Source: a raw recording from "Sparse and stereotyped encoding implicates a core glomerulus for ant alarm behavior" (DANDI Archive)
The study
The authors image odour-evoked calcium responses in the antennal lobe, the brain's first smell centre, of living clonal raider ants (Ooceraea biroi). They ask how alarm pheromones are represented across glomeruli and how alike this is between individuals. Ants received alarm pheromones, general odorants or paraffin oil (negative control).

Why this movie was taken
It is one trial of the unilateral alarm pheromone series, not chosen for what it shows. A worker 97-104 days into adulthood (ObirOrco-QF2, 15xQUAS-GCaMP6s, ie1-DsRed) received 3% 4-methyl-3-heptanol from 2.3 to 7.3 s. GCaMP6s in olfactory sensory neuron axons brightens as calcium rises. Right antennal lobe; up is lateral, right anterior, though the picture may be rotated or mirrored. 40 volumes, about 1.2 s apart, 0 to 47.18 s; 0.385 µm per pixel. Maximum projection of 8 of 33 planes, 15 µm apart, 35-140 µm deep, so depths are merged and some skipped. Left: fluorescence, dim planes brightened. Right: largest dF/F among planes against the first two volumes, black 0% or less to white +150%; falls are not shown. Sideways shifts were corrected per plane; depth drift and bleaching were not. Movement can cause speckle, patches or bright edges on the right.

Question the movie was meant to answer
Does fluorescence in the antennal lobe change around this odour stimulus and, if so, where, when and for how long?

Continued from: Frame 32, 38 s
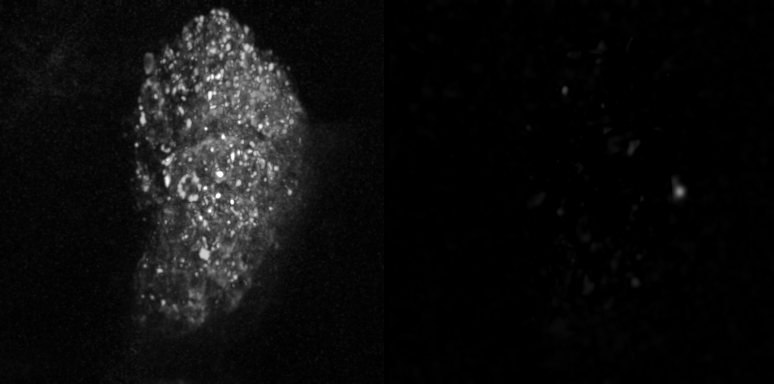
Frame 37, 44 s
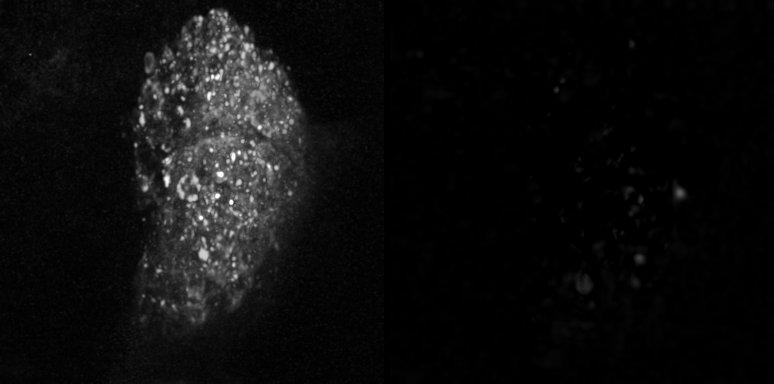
The antennal lobe has gone about 36 s past valve closure without any new broad sensory-axon activity, and its movements have become milder. No full displacement has followed the one at 36 s: the ring-shaped glomerulus near the middle stays closed, while the varicosities around it shift at 40–41 s, realign at 42 s and shift partly again now. These smaller shifts fit continuing body or gut movement at varying strength, with no fixed rhythm.

A rounded, glomerulus-sized patch in the medial part, inside the lobe and away from the earlier medial-tip response, is now distinct, with a smaller spot toward the anterior border. The patch was clear at 40 s, absent at 41 s and faint at 42 s, coming and going faster than GCaMP6s would probably allow. Its best views, now and at 40 s, share a similar grain pattern, so sampled depth is the likelier cause than spontaneous calcium.

The anterior edge spot persists throughout, dimming whenever its underlying grain weakens. When the lobe realigned at 42 s it was still nearly as bright as at 38 s, so the calcium response there outlasts the odour by more than half a minute.

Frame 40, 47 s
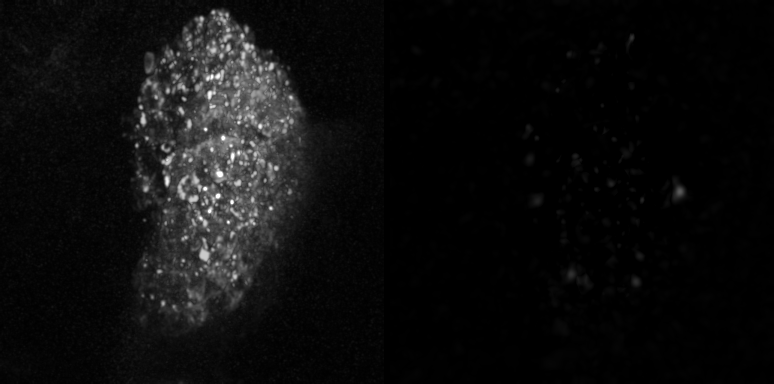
The antennal lobe ends the recording about 40 s after the odour valve closed with no broad sensory-axon activity, still making small movements. At 45 s the ring-shaped glomerulus near the middle was almost closed and the medial patch vanished within one volume. By 46–47 s the ring had opened slightly, new varicosities appeared around it, and an irregular pair of patches lay close to where the rounded one had been. Axons of a single glomerulus should brighten and fade in one territory, so this change of shape again points to a different depth being sampled. Faint spots strengthening along the posterior edge fit the same partial shift.

The anterior edge spot dimmed at 45 s and recovered to about 60% above baseline at 46 s, clearly below its 23–25 s peak, so its calcium is falling but not yet back at rest.

Across this trial, two small groups of sensory axon endings, at the anterior edge and the medial tip, rose together from about 8 s. They did so in matched settled and displaced positions, and again in a second recording of this odour in the same ant, so 4-methyl-3-heptanol probably drove them. Repeated movement means weak or brief responses elsewhere, or in skipped depths, cannot be excluded.

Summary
Olfactory sensory neurons in the antenna send axons to antennal lobe glomeruli, generally one receptor type per glomerulus, where calcium entry triggers transmitter release. GCaMP6s reports calcium in these axon endings only. At rest (0 s), dense varicosities and a few ring-shaped glomeruli glowed unevenly. While the odour valve was open (2.3–7.3 s), faint patches appeared at 4 s, but by 5–6 s the lobe was moving, and near-realignment at 7 s removed most of the brightening. The lobe then shifted repeatedly, clearly at 8–10, 13, 17, 21, 24, 31 and 36 s, often opening the middle ring into an arc and scattering patches, then settling. Movements were milder after 38 s. Through this movement, two small sites rose from about 8 s: endings at the presumed anterior edge, peaking near 100% above baseline at 23–25 s and still about 60% at 46 s, and a fainter glomerulus-sized patch at the medial tip, steady from 10 to about 18 s and gone by about 30 s.

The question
Fluorescence did change around the odour, probably as a sparse calcium response in two places: the anterior edge and the medial tip. Both appeared at 8–10 s, about 6 s after the valve opened, a delay that odour travel may explain, and lasted roughly 20 s at the medial tip and over 38 s at the edge. Movement is an unlikely cause: the lobe was in nearly the same position at 7 and 11 s, and at 6 and 10 s, yet the sites were dark only in the earlier volume of each pair. The same two sites rose at the same time in a second recording of this odour in the same ant, and a medial-tip patch rose with similar timing in another ant, whereas 6-methyl-5-hepten-2-one in this ant did not clearly raise either. No paraffin oil trial was compared. The faint lateral patch at 4 s faded by 5 s, and the middle patch at 5–8 s brightened only with displacement. Widespread brightening at 6, 8, 10, 17 and 31 s coincided with changed anatomy, and settled volumes were nearly empty apart from the two sites, which argues against broad activation. Weak, brief or unsampled responses cannot be excluded.

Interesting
1. The lobe moves in recurring bouts between similar positions, about every 3.6 s from 10 to 31 s, then less regularly and more mildly. Gut or muscle pumping could drive this, and odour might modulate it. I am confident of the movement, not its cause. Faster imaging of a calcium-independent marker, with body video and paraffin oil trials, would test both.

2. The two responding sites decay very differently: the medial tip returns to baseline while the anterior edge endings stay raised for over 30 s. Different receptor types may bind the odour for different times, or some sensory neurons may keep firing after an alarm signal. The different courses are clear; the reason is a guess, and the edge brightness also dips when the lobe moves. Measuring odour at the antenna, and recording from the sensory neurons while varying pulse length, would separate lingering odour from prolonged firing.

3. Some glomeruli look like beaded shells with dark centres, suggesting that sensory axons end mainly in an outer rim, as in honeybees (PMC4148592), leaving the core to other neurons. I am moderately confident of the shells, but the core's contents are a guess. Fine-step stacks with synaptic and projection-neuron labels, or electron microscopy, would test this.

